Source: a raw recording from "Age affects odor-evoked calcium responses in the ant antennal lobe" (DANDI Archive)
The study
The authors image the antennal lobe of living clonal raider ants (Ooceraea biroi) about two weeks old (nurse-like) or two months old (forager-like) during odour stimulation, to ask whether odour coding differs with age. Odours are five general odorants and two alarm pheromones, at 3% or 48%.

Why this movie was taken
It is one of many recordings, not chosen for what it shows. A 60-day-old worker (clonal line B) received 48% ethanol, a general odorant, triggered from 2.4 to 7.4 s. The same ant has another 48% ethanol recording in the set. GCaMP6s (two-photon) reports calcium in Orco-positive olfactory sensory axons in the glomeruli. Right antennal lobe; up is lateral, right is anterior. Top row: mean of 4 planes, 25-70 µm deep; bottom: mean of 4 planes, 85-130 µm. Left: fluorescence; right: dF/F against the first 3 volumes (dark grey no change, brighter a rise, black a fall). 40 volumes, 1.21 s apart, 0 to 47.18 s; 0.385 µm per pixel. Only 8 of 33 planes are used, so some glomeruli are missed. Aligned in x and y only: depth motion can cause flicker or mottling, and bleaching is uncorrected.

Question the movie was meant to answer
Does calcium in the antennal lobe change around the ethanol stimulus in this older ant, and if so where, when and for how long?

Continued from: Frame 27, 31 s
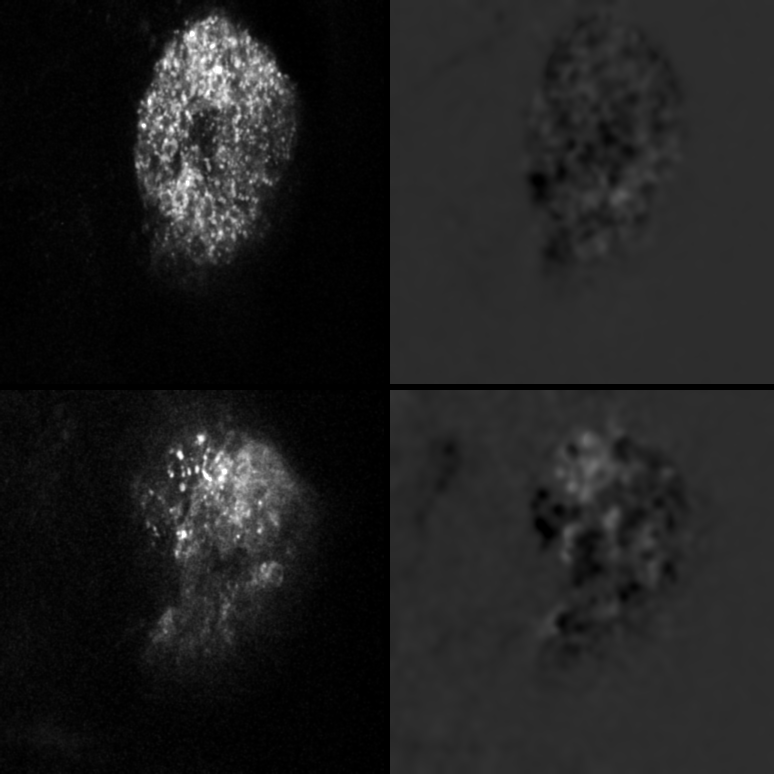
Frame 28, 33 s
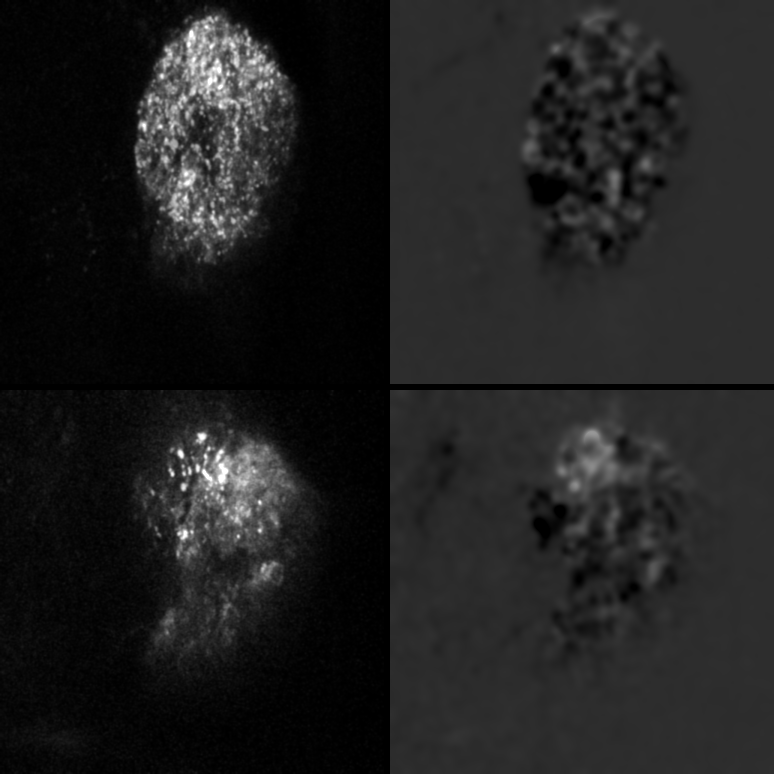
The antennal lobe moves further from its starting position about 25 s after ethanol ended, probably in the opposite direction from the earlier excursions. The deep posterolateral rise strengthens into a rounded patch with a brighter lateral rim, while more and larger puncta appear in the fluorescence. Calcium entering terminals of one glomerulus could brighten such a patch, but it would not add new puncta or explain why the superficial slab changes too.

There, a fine mosaic appears strongly, but it is not the earlier one: its texture has little in common with the excursion at 29 s, the lateral rim is no longer uniformly dark, and rises and falls occupy new places. This is the main support for a reversed direction. A small loss at the posterior margin grows into a compact dark area. It could suggest an inhibited glomerulus, but its growth with the mosaic favours displacement. The structure posterior to the deep lobe remains below baseline, as it has since about 28 s. The superficial slab's delayed change fits movement partway through the 31 s volume, though progressive tilt remains possible.

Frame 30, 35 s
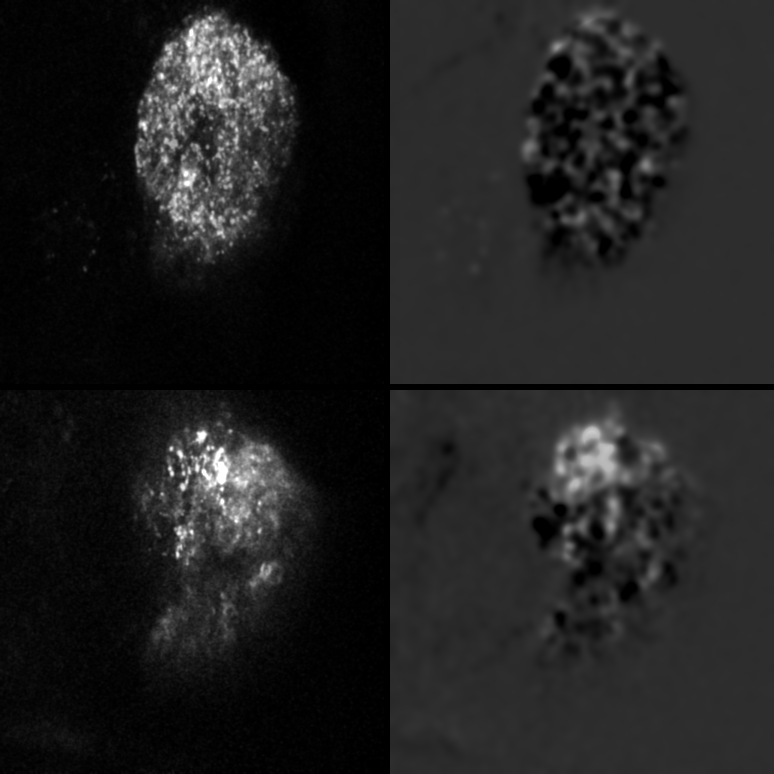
The antennal lobe moves further along its reversed displacement and then nearly holds there, about 26 to 28 s after ethanol ended, so this late deep rise is probably not an odour response. The deep posterolateral patch brightens mostly by 34 s and changes little by 35 s. Spontaneous calcium entry into terminals could produce such a rise and plateau, but the superficial mosaic deepens over the same interval, a second compact loss grows at its posterolateral edge, and tiny puncta outside the lobe on its posteromedial side become clearer. Sensory-axon calcium would not explain that last change.

The compact deep areas that darkened at 29 s now part ways. The posteromedial one is low again, but the anteromedial one is at or above baseline, and new losses lie beside it, the deepest about 13 µm away. Inhibited glomeruli would stay in place; losses that move with the direction of the shift fit structures entering and leaving the slab. The posterior-edge puncta stay low.

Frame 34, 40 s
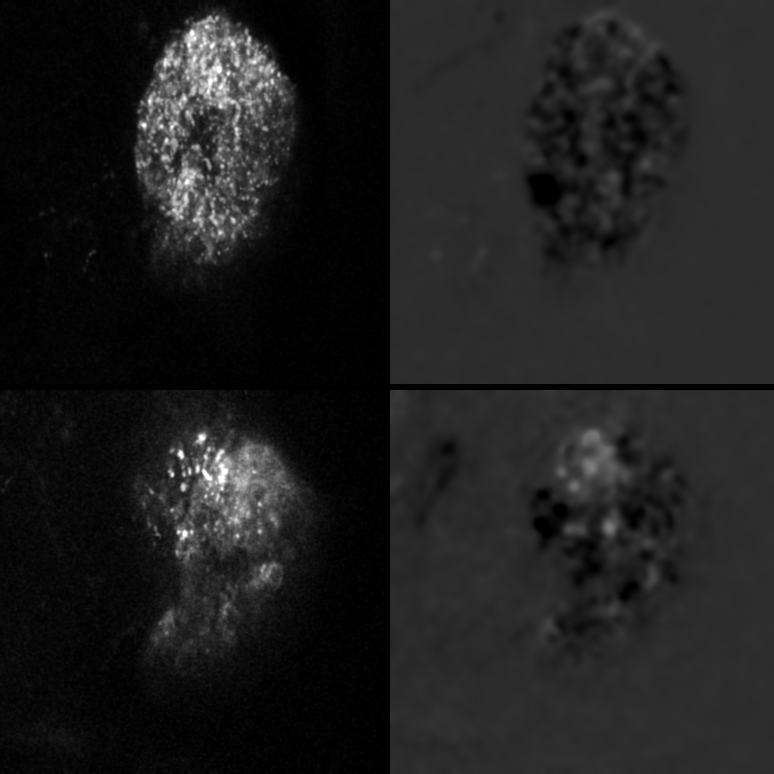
The antennal lobe holds its reversed displacement until about 39 s and then moves most of the way back within one volume, roughly 32 s after ethanol ended, without an odour response in the sensory axons. The deep posterolateral rise stays almost fixed for four volumes, from 35 to 39 s, then drops to about a third of its height just as the superficial mosaic collapses. Calcium clearing from one glomerulus through slow GCaMP6s should decline more gradually and would not reset the other slab, so the plateau probably reflects a held posture.

The return is incomplete, since part of the deep rise remains and the posterior-edge puncta stay low. Weak superficial change with a modest deep rise resembles 31 s, so that state may be an intermediate position rather than the mid-volume movement I favoured at 33 s.

The compact superficial loss at the posterior margin outlasts the mosaic, so their link is looser than I suggested. Residual offset is possible, but local inhibition cannot be excluded. Mild, widespread dimming may include bleaching.

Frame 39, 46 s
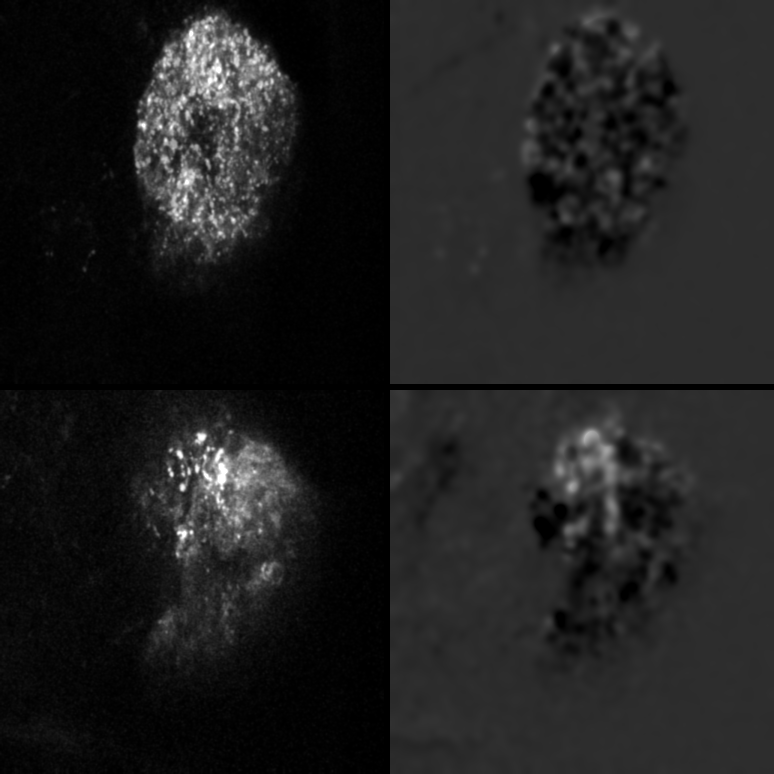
The antennal lobe goes through two more reversed excursions, about 33 to 39 s after ethanol ended, and the sensory axons show no new response separable from them. The deep posterolateral rise strengthens at 41 to 42 s, weakens at 44 s and builds again by 46 s. Each time it leads the superficial slab, which is nearly flat at 41 and 45 s before its mosaic returns one volume later. The same order occurred from 31 to 33 s, which supports an intermediate position, with the two slabs passing through their reference alignments at different moments.

A narrow deep rise between the posterolateral puncta and the anterolateral neuropil strengthens with the patch. It may be an axon bundle entering the slab; a spontaneous calcium rise is less likely.

The compact superficial loss at the posterior margin persists throughout. At 41 and 45 s, when the slab is nearly flat, its puncta keep their baseline arrangement but are about a third dimmer. Simple replacement of tissue fits this poorly. Lower calcium in these terminals, local bleaching or shading by tissue above are all possible, and at this delay a link to ethanol would be a guess.

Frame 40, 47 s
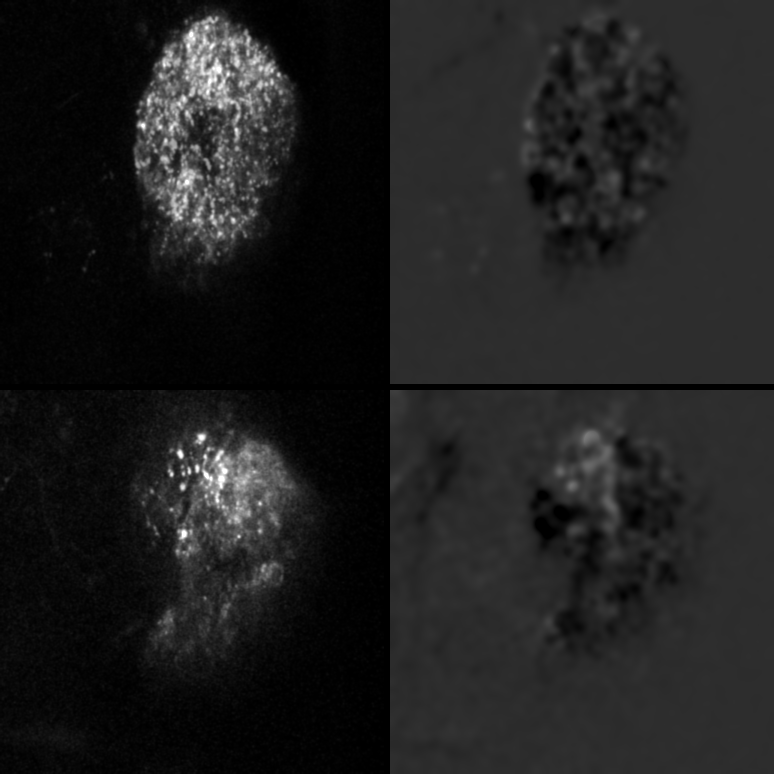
The antennal lobe starts back from its latest reversed excursion as the recording ends, about 40 s after ethanol stopped, and the lateral axons that rose with the odour remain at their starting signal. The deep posterolateral rise and the narrow rise beside it weaken together within one volume, while the superficial mosaic softens, so one partial shift probably moves both slabs. Calcium clearing from the terminals could dim the deep patch, but would not also soften the superficial rises and falls.

The posterior-edge puncta remain far below baseline, so the return is incomplete or these terminals have truly dimmed. The compact superficial loss at the posterior margin shrinks slightly with the mosaic, so displacement probably enlarges it, but its dim centre is still there and remains unexplained.

Over the whole recording one area behaves as an odour response should: the superficial lateral patch rose during ethanol, outlasted it and decayed over about 10 s, beyond what position explains. Weaker responses may be masked by movement, or lie in unsampled planes.

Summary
Olfactory sensory neurons carry odour signals from the antenna into antennal-lobe glomeruli. Receptor-Orco channels excite them, and calcium entering their terminals drives transmitter release; GCaMP6s reports that calcium. In this 60-day-old ant, the axons stay near baseline through 2.4 s. About 1 s after the ethanol trigger the lobe shifts, and fluorescence changes in both slabs. By about 5 s a small lateral patch of superficial axons brightens by 15 to 20%; it stays raised past the end of ethanol and fades by about 20 s. From 10 s a fine mosaic of rises and falls overlies it, with brief returns toward baseline at 15, 21, 28 and 30 s. From 31 s the pattern is different: deep posterolateral neuropil brightens. This holds until 39 s, falls to a third at 40 s, then recurs until the end. Many puncta appear or vanish within one volume and recover in similar arrangements, so the lobe probably moves in depth, first one way and then the other.

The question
Calcium probably does change with ethanol, in one place: a superficial lateral patch about 13 by 7 µm, perhaps one glomerulus. It rises between 4 and 5 s. At 7 s it is 15% above baseline while the slab around it is almost at rest. It peaks at 10 to 11 s with help from displacement, and falls to 7% at 21 s, again near rest. Compared at matched positions it was about twice as bright at 10 to 12 s as at 22 to 27 s. A posterior-margin patch follows a similar early course but lies on an edge, so it is only a candidate. The late deep rise begins over 20 s after odour offset and is probably movement. A superficial lateral area also rose during 48% ethanol in another ant of 61 days, and faintly in a third of 60 days. This ant's other ethanol recording moved too much at that time to confirm it. Weaker responses may be masked or lie in unsampled planes, and one recording cannot address age.

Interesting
First, the lobe seems to leave and revisit similar positions, in two directions. Muscle, gut or antennal activity could push the brain, and the first shift may be a reaction to ethanol or airflow. I am fairly confident about movement, but not its cause. Filming the ant during ethanol and air-only trials, with a calcium-insensitive reference dye, would test this.

Second, the lateral response outlasts a 5 s odour by about 10 s. Lingering ethanol, slow GCaMP6s decay or release from calcium stores, as in fly sensory terminals [PMC3226658], could each do this. Measuring the odour at the antenna and blocking store release would separate them.

Third, the deep posterior-edge puncta lose about a quarter of their signal between 10 and 13 s and never recover, even when their neighbours do at 15, 21, 28 and 40 s. Bleaching would not fall in a few seconds and then stay flat, so lasting tilt is likeliest; prolonged presynaptic inhibition is possible but weakly supported. A compact superficial area at the posterior margin also ends about a third dimmer. Depth-corrected repeats without odour, then with GABA receptors blocked, would help.

